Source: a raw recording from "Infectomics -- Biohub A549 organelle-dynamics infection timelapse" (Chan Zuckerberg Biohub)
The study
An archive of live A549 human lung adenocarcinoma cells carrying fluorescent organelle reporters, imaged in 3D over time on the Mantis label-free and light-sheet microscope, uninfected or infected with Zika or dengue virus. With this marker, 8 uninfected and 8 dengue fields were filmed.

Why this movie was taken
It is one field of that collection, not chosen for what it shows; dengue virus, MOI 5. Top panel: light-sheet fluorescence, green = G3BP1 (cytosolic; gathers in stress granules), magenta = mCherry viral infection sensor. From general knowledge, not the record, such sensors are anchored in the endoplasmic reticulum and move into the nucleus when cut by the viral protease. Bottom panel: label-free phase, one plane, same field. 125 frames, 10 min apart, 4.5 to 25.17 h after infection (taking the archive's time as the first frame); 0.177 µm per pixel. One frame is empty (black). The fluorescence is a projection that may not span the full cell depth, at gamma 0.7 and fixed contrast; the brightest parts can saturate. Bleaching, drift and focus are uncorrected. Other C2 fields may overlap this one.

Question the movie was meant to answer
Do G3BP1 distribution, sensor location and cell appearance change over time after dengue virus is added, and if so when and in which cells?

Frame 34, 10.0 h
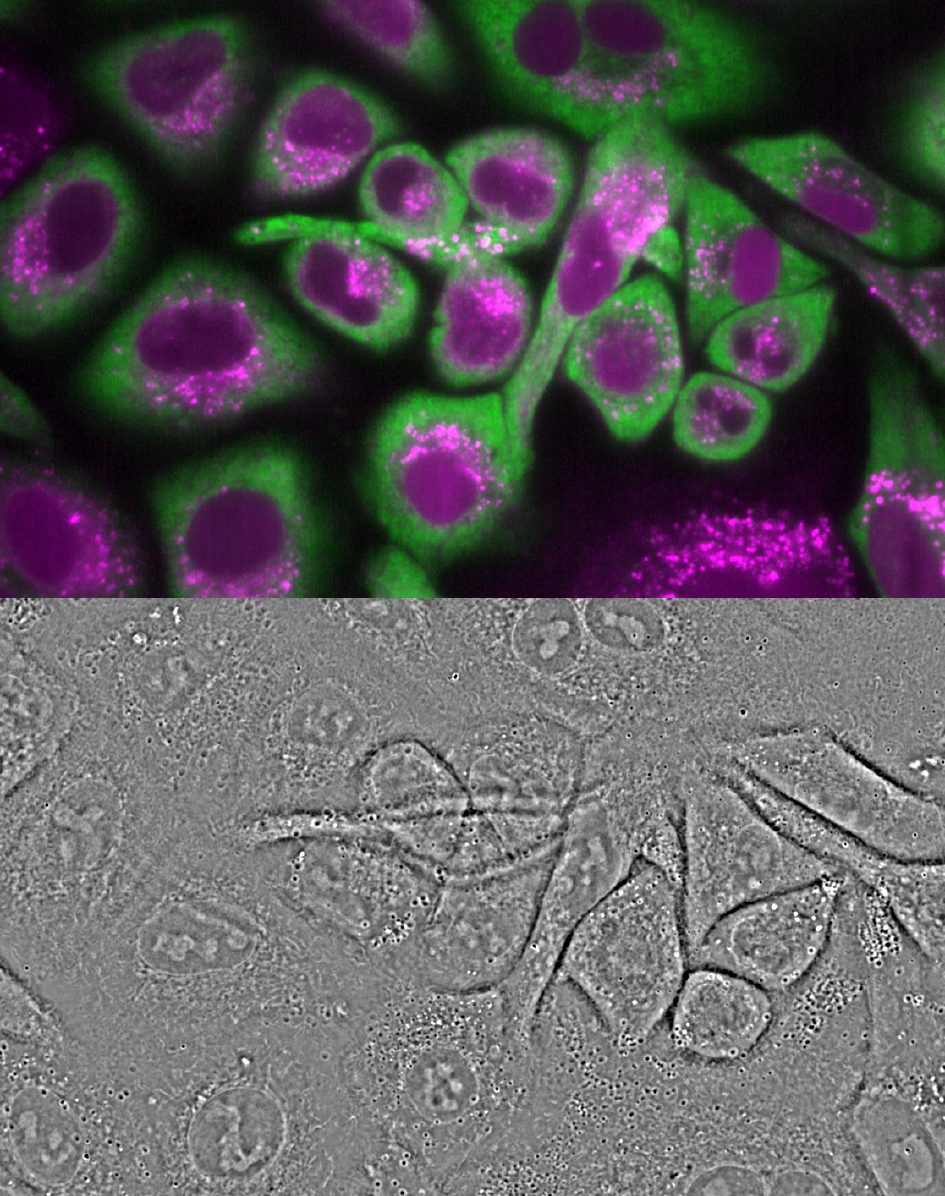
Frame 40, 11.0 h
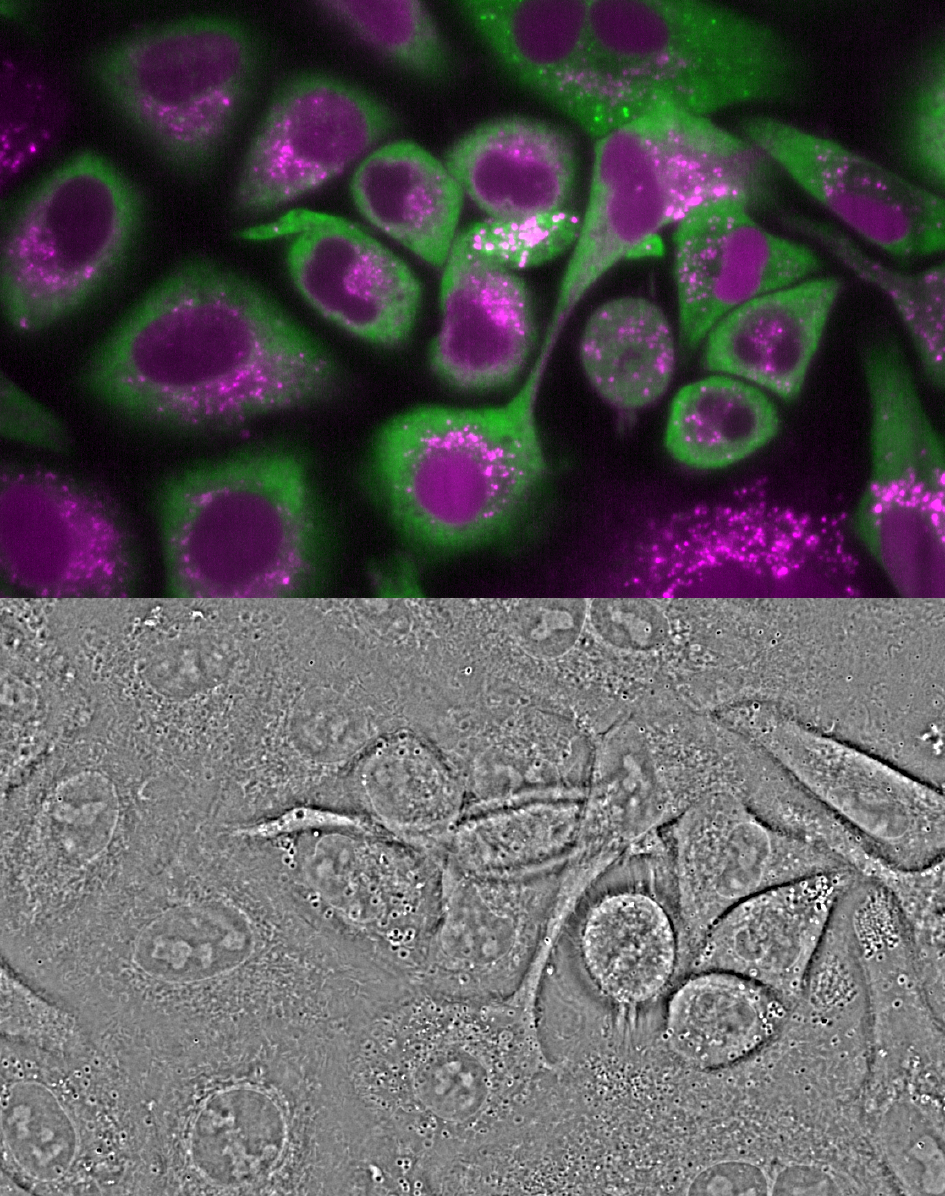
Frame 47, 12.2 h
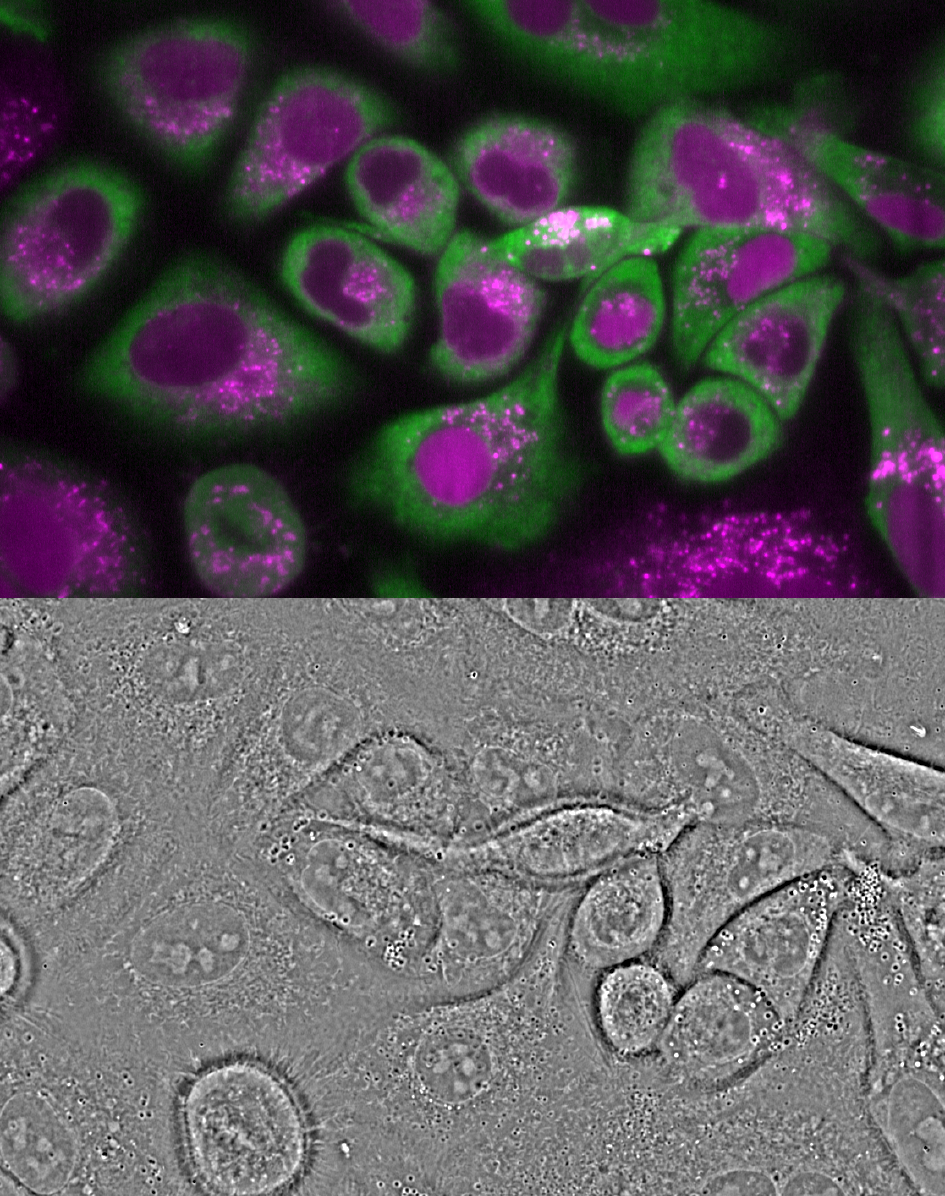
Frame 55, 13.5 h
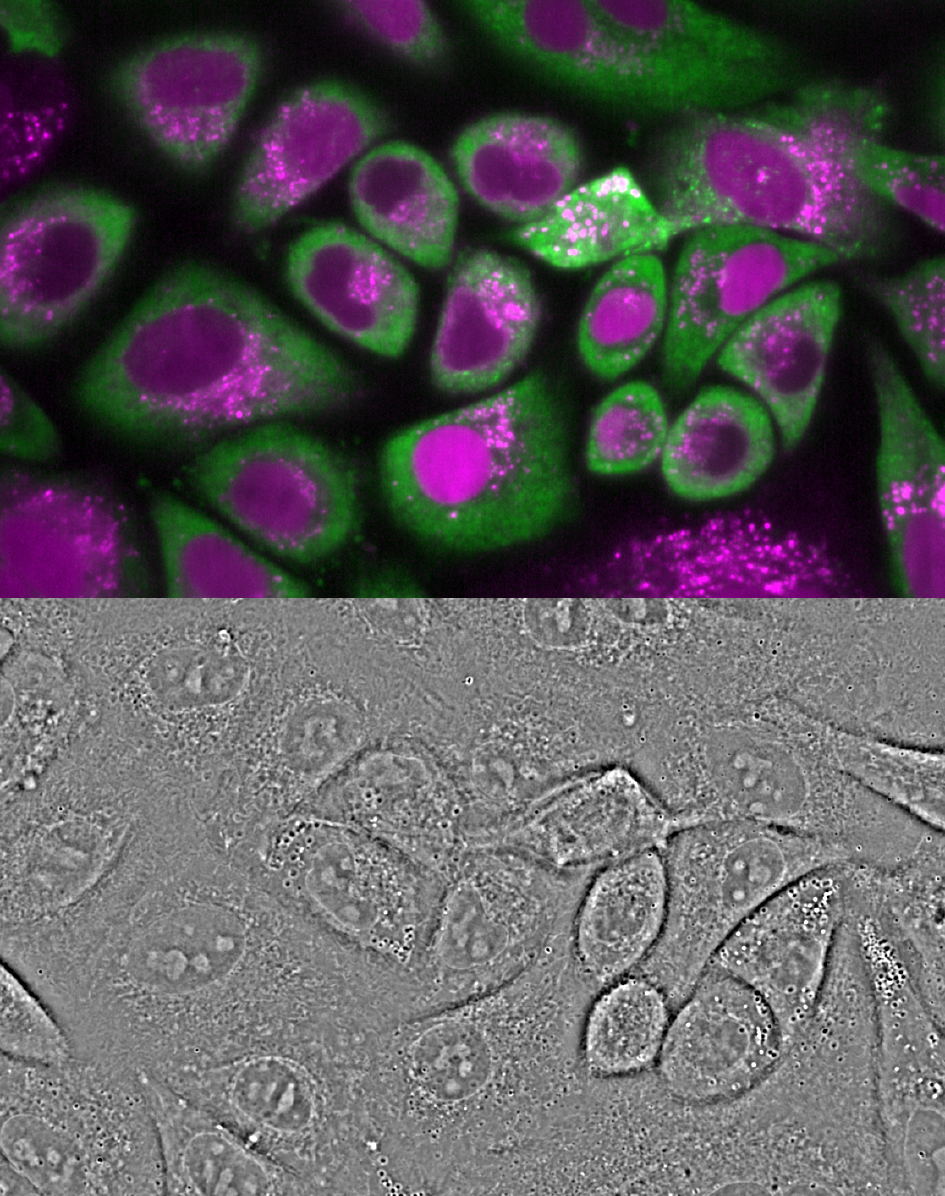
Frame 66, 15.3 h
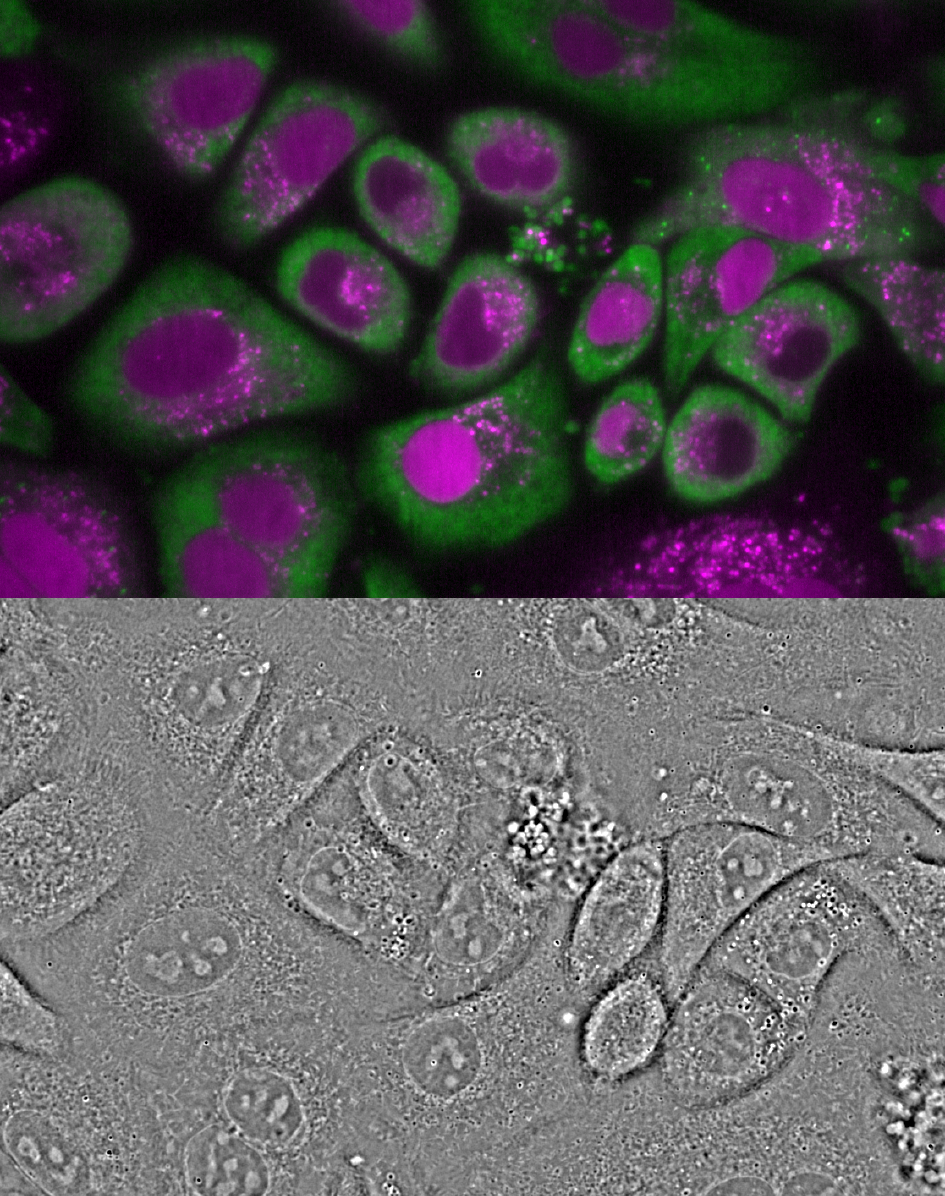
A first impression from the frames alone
Two sister cells resist the nuclear sensor rise to the end. Seen: sisters from the 9.5 h division keep dark nuclei to 25.2 h, without clear granules or blebbing, while touching sensor-positive cells. Both carry sensor puncta, so the reporter is expressed. Known: at MOI 5 few cells should escape input virus, although productive infection is very variable. Inference: shared state inherited from the mother (missed infection, pre-existing antiviral state or poor cleavage) is more economical than two independent escapes. Two cells are only one lineage.

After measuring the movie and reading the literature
Two sister cells showing no dengue sensor signal
In a dish dosed with dengue virus, two daughters of one cell kept an apparently uncut infection sensor to 25 hours, while all 10 other nuclei measured in that field at 22 hours had switched on; why this one pair was spared is untested.

One cell in this dengue field divides at about 9.5 h, and both daughters stay sensor-negative to 25.2 h. The tests that would explain it are missing: nobody stained these cells for virus or antiviral proteins. The most apt sister comparison available, within this field and without this pair, was not significant (p=0.24, 5 pairs).

The observation itself stands. Nuclear sensor was 0.078 in the mother at 4.7 h and 0.067 and 0.082 in the daughters at the end. At 22 h the pair were 2 of 12 measured nuclei in the field; the other 10 read 0.32-0.65, and 0 of 27 in two other fields were dark. These are chosen points, not a census. Uninfected nuclei spanned 0.012-0.103; the pair sit near the top, so slight cleavage is possible. Nuclear/cytoplasmic ratios overlapped between groups and two positive cells had low or visibly dim late nuclei.

The reporter is present and looks intact: both cells have a nuclear rim, ER-like signal and puncta. A projection of partial depth could hide weak nuclear signal, and did make single readings unreliable in rounded cells. It is unlikely to create a dark interior inside a sharp rim, repeatedly, in two cells beside bright nuclei. Averaging over a small disc instead tends to raise the value when puncta overlap, as in T1 soon after division.

The likeliest explanation is that the mother's lineage was not productively infected, or would have become positive after filming. Another cell stayed dark until 13.3 h before its track rose. A shared cause is favoured because random escapees would rarely be sisters: 5-11%, or 1.5% by another count, both post hoc. Eight of 12 presumed pairs were within 1.35-fold; four were not, including pair B, which was left out of the permutation. The pooled result without the target (p=0.006, 10 pairs) is therefore suggestive only: it mixes fields, ignores inherited sensor expression and leaves out B. An antiviral state or failed cleavage is untested.

The nearest paper opened, PMC9640912, used a similar reporter and found onset near 8 h, with no sister analysis in the passages read. PMC5826272 found no uninfected cells late, and PMC9910831 reports heritable interferon fate in fibroblasts. What remains new is one tracked pair. It calls for staining tracked sisters, not for a claim about inheritance.

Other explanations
Mechanisms (with the best explanation these sum to 1):
1. Very late onset: N4 stayed at 0.08-0.10 to 13.3 h, divided, and one followed daughter reached 0.45 by 22.7 h. The pair had not risen by 25.2 h. 0.25, counted within the best explanation.
2. Inherited antiviral state: fits, no marker, no direct evidence. 0.10.
3. Infected but protease or sensor cleavage blocked: an intact rim fits; survival and no visible granules argue weakly against. 0.12.
4. Artefact (focus, projection, contrast, missing sensor): rim and dark interior recur in two cells over many frames beside bright nuclei. 0.03 for the whole effect; slight hidden cleavage is not excluded.
5. Other: 0.05.
Separate question, two independent escapes instead of a shared cause: about 0.25, since one pair cannot exclude it.
Division itself as protection is rejected: pairs A, D, E, G and K divided during filming and became positive.

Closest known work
Nearest opened: PMC9640912 (passages). ER-anchored protease-cut dengue reporter in U2OS cells, MOI 10: nuclear signal from about 8 h, half-maximum about 14 h. Same readout; the passages read have no sister or escape analysis.
PMC5826272 (opened, passages): single-cell RNA in dengue-infected Huh7, MOI 1 and 10. Wide variation in virus amount, bystanders early, but no uninfected cells recovered late, which goes against easy escape. No lineage.
PMC9910831 (opened, passages): transiently heritable interferon response in mouse fibroblasts given poly(I:C); neighbours assumed to be sisters.
PMC6039982 (abstract only): A549 pedigree correlations under a toxin.
PMC8100109 (abstract only): poliovirus single-cell timing.
What is left as new: one directly observed A549 division under dengue whose two daughters both stay sensor-negative. It is a single example.

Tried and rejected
Automatic nuclear segmentation merged nuclei with cytoplasm; hand-placed points replaced it. Nuclear/cytoplasmic ratios were noisy and overlapped. Two green-spot counters failed. One survey point at the frame edge (0.0) was dropped. Pairs with a daughter out of view or of uncertain identity were not used, and pair B was left out of the permutation although discordant. Not run: expression-normalised sister test, permutation with B, within-field tests in the other two fields, full census. Nine literature searches showed no tracked-sister dengue study among the results returned; that is not proof of absence.

